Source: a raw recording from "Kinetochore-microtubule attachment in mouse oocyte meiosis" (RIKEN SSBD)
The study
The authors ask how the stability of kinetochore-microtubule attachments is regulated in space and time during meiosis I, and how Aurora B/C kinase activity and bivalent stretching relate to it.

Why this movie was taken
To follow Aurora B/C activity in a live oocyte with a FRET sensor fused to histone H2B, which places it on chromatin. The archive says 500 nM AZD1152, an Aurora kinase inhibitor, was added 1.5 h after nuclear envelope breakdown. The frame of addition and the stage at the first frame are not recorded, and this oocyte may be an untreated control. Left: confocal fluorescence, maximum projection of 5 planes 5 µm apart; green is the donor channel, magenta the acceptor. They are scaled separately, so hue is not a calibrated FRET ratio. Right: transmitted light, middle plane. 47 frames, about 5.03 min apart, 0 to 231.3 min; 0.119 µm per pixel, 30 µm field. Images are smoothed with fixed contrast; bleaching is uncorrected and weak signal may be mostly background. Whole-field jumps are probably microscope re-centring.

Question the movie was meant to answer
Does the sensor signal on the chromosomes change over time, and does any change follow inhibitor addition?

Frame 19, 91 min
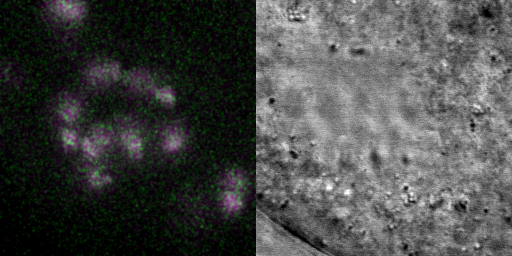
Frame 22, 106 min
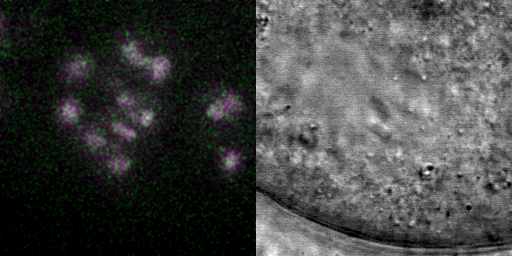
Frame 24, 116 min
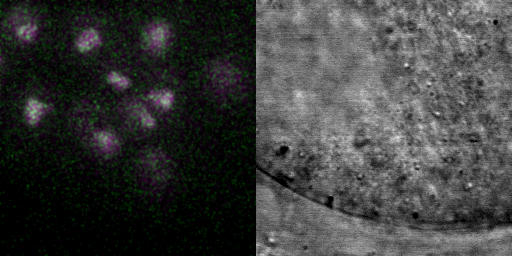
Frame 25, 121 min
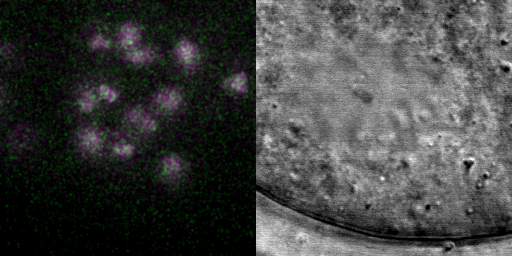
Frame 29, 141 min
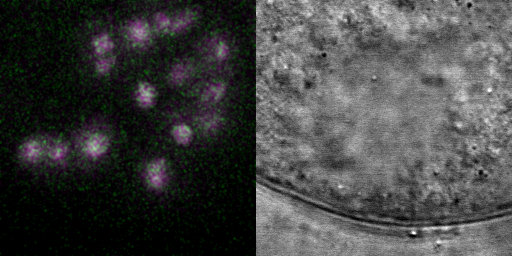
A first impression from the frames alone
Unaligned bivalents turn together for about an hour, pause, and then turn the other way. Seen: the pattern swings by about 8 to 14° per five-minute step in one sense from about 86 to 151 min, with slowing and local exchange around 101 to 106 min, pauses at 156 min and turns back until 181 min. In two steps where granules could be matched, they turned about 3° against 10 to 12° for the bivalents. Inference: something connects bivalents more than 20 µm apart and turns them relative to nearby cytoplasm. This could be a young spindle, an actin network or a local vortex. A reversal argues against steady one-way flow. Tilt and rolling contribute an unknown part.

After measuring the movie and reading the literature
Scattered egg chromosomes turn together within the cytoplasm
In one mouse egg of four examined, the still-unaligned chromosomes wheeled round together by roughly 125-140 degrees over about an hour, paused and turned partly back, and in the steps where nearby granules could be read reliably the granules hardly turned.

Mouse oocytes build the first meiotic spindle without centrosomes, and their paired chromosomes (bivalents) stay scattered for hours. The question was whether the bivalents of this oocyte turn together, and whether they turn within the cytoplasm or because the egg rolls.

Three tests the claim needs could not be run: imaging of microtubules and actin, granules at every depth, and comparison by drug treatment. What carries the bivalents is therefore untested, and all that follows concerns 1 of 4 oocytes.

The turning is seen. Registering each frame onto the next, the pattern is mostly quiet until 86 min, then turns one way until 151 min by 124-138° in total, slows at 101-106 min, stops for one step, and turns back by about 44°. Twelve of 13 forward steps and all five reverse steps exceed the unrelated-frame null, two of the latter narrowly. Overlays agree. Spot matching shows inner and outer bivalents turning alike in well-matched steps, but is erratic where few spots match. The reader's description holds.

The stated refutation was granules turning by the same angle. In 4 of 13 forward steps (18, 19, 20, 25) all four granule settings give 0 to 2° while bivalents turn 10-14°. Three further steps agree under the final mask but not another; step 30 is ambiguous and four are unreadable. A synthetic 13° turn was recovered as 15°, so co-rotation would have been visible. Evidence is not uniform: granules 5-10 µm out follow the bivalents at step 22 and partly at step 19, and a weak tile method gave near-equal turning at steps 25 and 34. Some cytoplasm may be dragged along. The cluster's azimuth also shifts by about 45°, so rolling may add up to a third, but rolling alone does not explain the turn. The reverse phase is less secure.

The data are a projection of five planes, while granules come from one. Tilt could distort angles, and cytoplasm at other depths might turn; projection alone is unlikely to give a single in-plane rotation fitting the group so well.

The best explanation is a young or unanchored spindle turning as a body (0.5, inferred). An enclosing network and a local vortex remain open. The other movies give no clear repeat: L13 is weak and mixed, L25 untestable, L19 without a run.

The source paper could not be opened; its record is silent. The nearest paper opened describes spindle rotation in meiosis II mouse eggs. What is left as new is a single scattered meiosis I array that turns and partly reverses.

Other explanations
1. Whole-oocyte rolling. For: cluster azimuth about a fitted oocyte centre moves from about 238 to 282° between frames 18 and 31 (rough, radius fixed), and step 30 granules turn with bivalents in some settings. Against: granules near 0° in steps 18, 19, 20, 25; azimuth moves 45° while bivalents turn 124-138°; azimuth does not fall in the reversal (290 to 297°, frames 32-37). Probably adds up to a third; as sole cause 0.1.
2. Local vortex or dragged cytoplasm. For: partial following at 5-10 µm (steps 19, 20, 22); the clear zone has no granules. Against: 10-14 µm granules give 0-2° in steps 18, 20, 22, 25 (+4° at step 19). 0.15.
3. F-actin or other enclosing network without a spindle. For: distant outliers take part. No direct test. 0.15.
4. Tilt in depth seen in projection. For: bivalents fade and leave focus; depth was discarded. Against: one in-plane rotation fits at NCC up to 0.78. Adds to errors; as sole cause 0.07.
5. Registration artefact. Against: null pairs, quiet early run, overlays. 0.03.

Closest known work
Nearest opened: PMC8448345 (passages): spindle rotation in activated meiosis II mouse eggs, with streaming measured by PIV. Same: a spindle and its chromosomes turn inside a mouse egg. Differs: meiosis II, cortical spindle reorienting after activation. Left as new: a scattered meiosis I array, deep in the egg, turning over 120° and partly back, in 1 oocyte.
- PMC6959240 (opened, passages): actin-driven meiosis I spindle migration; its model lets a rigid spindle rotate. Passages read report no measured chromosome rotation.
- PMC10014578 (opened, passages): actin-driven inward chromosome clustering in human and pig oocytes; says mouse oocytes form no such cluster.
- PMC4501430 (opened), PMC7253481 (opened), PMC12457643 (opened): mouse spindle bipolarization; no relevant rotation in the returned passages.
- PMC9235856, PMC6120957 (not opened, abstracts): chirality and torques in mitotic spindles, a twist and not whole-body turning.

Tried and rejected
- Tile matching with RANSAC: inliers hardly exceeded the shuffled null, so not used; its contrary values (steps 25, 34) are reported above.
- Local PIV: few windows passed, many in cortex or clear zone. Fits: -0.5, -0.2, 0.7, 0.7, 2.2° in steps 18, 19, 20, 22, 25; -3.2 and -4.3° in steps 17 and 26. Weak support only.
- Fixed camera pattern as the cause of 0° granule matches: rejected, because matches occur at non-zero shifts (about -11, -6 px at step 18) and turning the next frame by 13° gives 15° (steps 18 and 25).
- Bivalent long axes: almost none could be segmented, so spindle axis is unknown.
- Cortex direction: a rough rolling measure only.
- AZD1152 link: cannot be tested.

